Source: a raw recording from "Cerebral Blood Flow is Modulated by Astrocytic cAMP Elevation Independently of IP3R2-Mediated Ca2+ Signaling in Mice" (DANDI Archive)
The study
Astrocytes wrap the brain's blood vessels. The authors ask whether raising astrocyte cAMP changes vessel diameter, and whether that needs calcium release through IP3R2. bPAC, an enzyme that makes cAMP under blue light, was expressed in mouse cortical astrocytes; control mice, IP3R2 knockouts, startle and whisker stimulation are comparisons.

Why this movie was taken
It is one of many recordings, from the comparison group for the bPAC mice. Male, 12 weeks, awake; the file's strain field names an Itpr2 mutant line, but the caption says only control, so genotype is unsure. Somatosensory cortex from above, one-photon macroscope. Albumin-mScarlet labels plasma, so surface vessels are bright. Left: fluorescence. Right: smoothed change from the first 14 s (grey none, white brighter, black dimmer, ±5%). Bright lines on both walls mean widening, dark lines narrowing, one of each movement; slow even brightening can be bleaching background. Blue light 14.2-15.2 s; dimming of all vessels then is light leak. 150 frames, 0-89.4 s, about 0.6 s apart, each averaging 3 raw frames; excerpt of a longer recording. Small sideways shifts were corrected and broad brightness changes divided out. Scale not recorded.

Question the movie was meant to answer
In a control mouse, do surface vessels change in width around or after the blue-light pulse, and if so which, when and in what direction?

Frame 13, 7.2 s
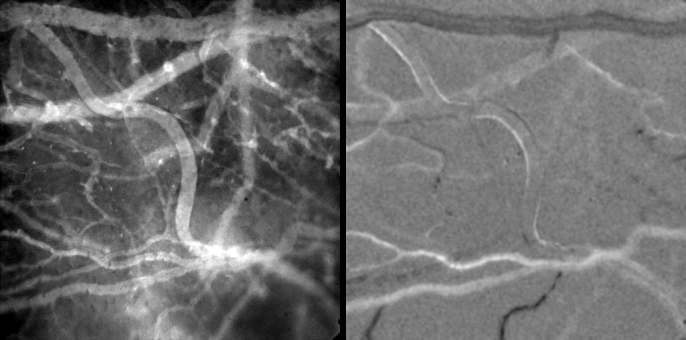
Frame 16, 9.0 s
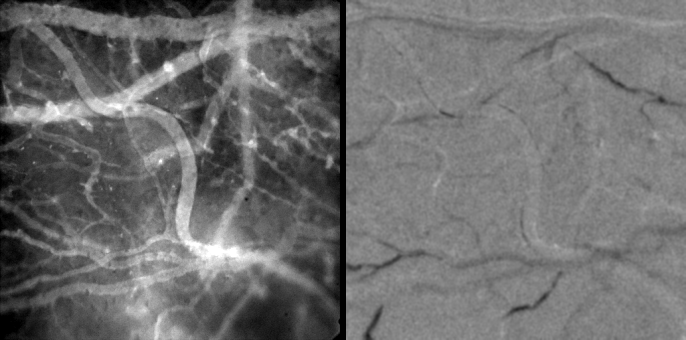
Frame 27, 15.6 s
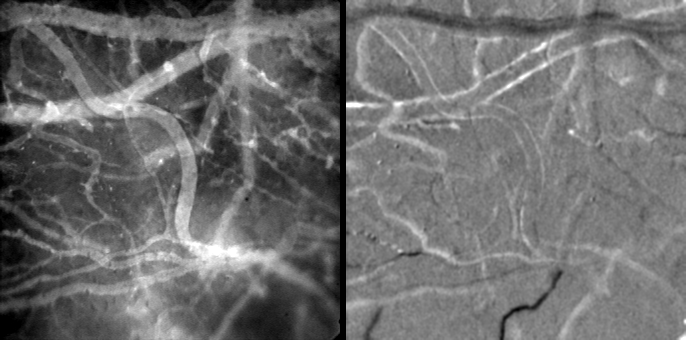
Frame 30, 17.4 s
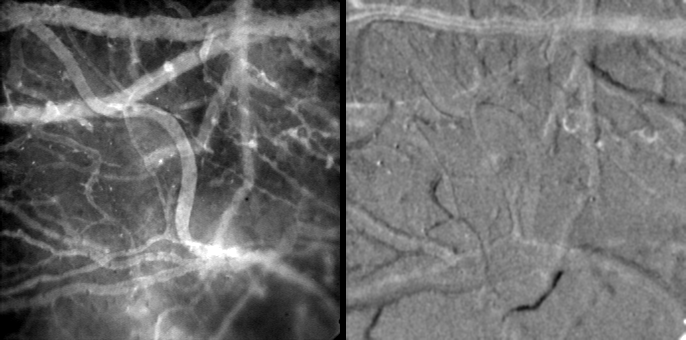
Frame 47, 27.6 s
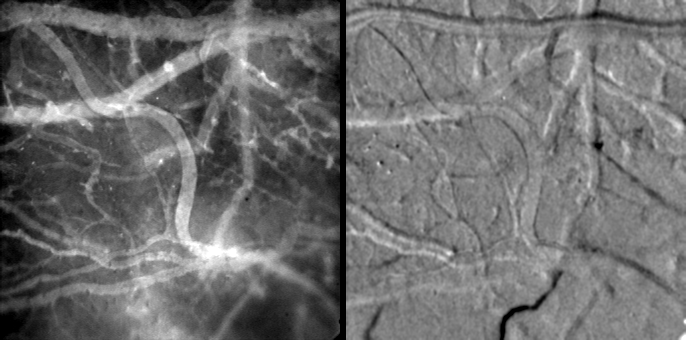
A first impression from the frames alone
When the artery widens, the inner wall of each curve moves most, so opposite walls move in the two opposite curves. Seen: at 7.2, 62.4, 66.0, 78.6 and 81.6 s the bright line lies on the inner side of the main bend and, in the same frames, on the inner side of the oppositely curved elbow. The outer wall of the elbow is dark in some of them (66.0 and 78.6 s). A sideways shift of the whole field could not brighten opposite walls in the two curves. The notes saw the side switching but did not relate it to curvature. Inference: dilation may come with slight straightening of the vessel. Alternatively, the wall may be freer on the inner side, for example next to a wider perivascular space. Either would make the artery push fluid unevenly with each cycle.

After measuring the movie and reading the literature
Winding brain artery widens toward its inner curves
In one winding surface artery of one awake mouse, the inner wall moved more than the outer in all 19 measured widenings at two curves, in 14 at a third and in only 9 at the sharpest, and five other recordings did not show the rule.

What fails comes first. The rule is not seen in any of five other recordings (2 of 8 curved stretches favour the inner wall), and in this movie it does not hold at every widening in the elbow. Perivascular space, the proposed cause, was not imaged and cannot be tested here.

What is seen is one winding vessel that widens and narrows every few seconds, lopsidedly. In 19 trough-to-peak widenings the inner wall moved more than the outer in 19 at the upper bend, 19 at the main bend, 14 at the bend before the trunk and 9 at the elbow; main bend and elbow agreed in 9. At the five frames listed, measured from the first 14 s, both the main bend and the elbow did follow the reader's description, outer elbow wall moving inward 0.13-0.40 px. The difference is slow: the elbow tracks slow width changes (inner 1.31, outer -0.57 px per px of width) and not fast ones (0.26, 0.25), so part may be drift after the disturbance around 27-40 s.

The main bend is solid: inner 1.00, outer 0.01 px per px of width, with the same answer from the left panel. Imposed symmetric dilation gave equal walls and an imposed shift did not mimic the pattern. Adding a lumen-brightness term left it at 1.11 and 0.01, and the change peaks at the vessel edge. Frame averaging and top-view projection would not favour opposite sides in alternate bends, though depth movement is invisible.

Is curvature the cause? Centreline shift follows signed curvature (r=0.92), but only four bends stand behind it. Against it, shift does not grow with sharpness: the elbow is sharpest and has the smallest fast shift (0.01 against 0.20-0.47). Elsewhere one-wall dominance is common and reproducible but switches sides where curvature does not. One comparably bent vessel, the elbow in rec_16130385, moves its outer wall more, although tissue moves there too. I therefore favour local tethering or uneven perivascular space that happens to match these bends; pial spaces are known to be asymmetric. Straightening through curvature remains possible. Uneven pumping of fluid is inference only.

The record does not mention this; the paper could not be found. The nearest print is a chick membrane artery whose bend changed radius with each heartbeat. What is left as new is vasomotion, mouse brain, and inner-wall dominance in successive opposite bends, in one vessel of one animal.

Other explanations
1. Whole-field shift or registration error: alternating bends exclude translation; under 5% for the main bend.
2. Tissue motion: tissue slope 0.14 against artery 0.68 at the upper bend; elbow -0.14 against 0.39, so opposite; main about zero; but tissue moved inward by 0.09-0.12 px in listed frames at the upper bend and elbow, against artery 0.32-0.39. A minor contributor, about 15%.
3. Brightness rather than movement: a faked 3% lumen brightening gave +0.39/+0.29 at the elbow. I then refitted with a lumen-brightness term: main 1.11/0.01, elbow 0.73/-0.13, listed-frame elbow 0.57/-0.26, so the result stands. About 10% at the elbow.
4. Plasma-layer redistribution: the change peaks at the steepest edge at three inner walls and 0.25 px inside it at the elbow. No sign of an inner layer, but plasma label alone cannot exclude it; about 10%.
5. Local anchoring unrelated to curvature: side switching without curvature reversal in rec_16130380 and rec_16130356 (split-half r 0.83, 0.93) and asymmetric pial spaces in print. About 55%. Four agreeing bends would arise by chance about 1 in 8 to 1 in 16.
6. Slow drift or refocus near the 27-40 s disturbance, for the elbow only: its slow part rests on few independent swings; about 35%.

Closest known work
Nearest: PMC4696805 (opened, a check, selected passages): in chick chorioallantoic arteries, one curved artery had wall displacement that varied in amplitude and direction with curvature geometry, with a cyclic change in radius of curvature. Same: curved vessel, lateral motion tied to bends. Left as new: awake mouse brain, vasomotion rather than heartbeat, and inner-wall dominance at successive opposite bends of one vessel.
PMC10351203 (opened, a check, selected passages): mouse pial perivascular spaces are typically asymmetric, short/long side about 0.5; supports unequal wall freedom; no bends or wall motion in the passages read.
PMC6242982 (opened, a check, selected passages): pial artery wall motion pumps CSF; diameter only in the passages read.
PMC7771676 (opened, a check, selected passages): simulated rigid artery motion complicates perivascular flow; imposed, not measured.
PMC9941497 (opened, a check, one passage): edges of one vessel whose displacements are not strongly positively correlated are filtered out as detection failures.
PMC7441569 (not opened): simulation of functional hyperemia and fluid exchange.

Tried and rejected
A first unpooled fit was noisy at weak edges; a too-strict edge threshold left almost no usable points and is discarded. A rule across movies: rejected. A curvature threshold that would excuse the other movies: not supported, since the rec_16130385 elbow is close in sharpness and the main movie's sharpest bend is the weakest cycle by cycle. Brightness as the source of the elbow signal: refit did not support it. Rec_16130376 set aside because tissue moves with the vessel (-0.23 to -0.57 at most positions). Rec_16130385's U branch and rec_16130380's left vessel barely change width (SD 0.045, 0.087 px). Could not be run: perivascular-space imaging, depth movement, a second vessel as winding as this one.

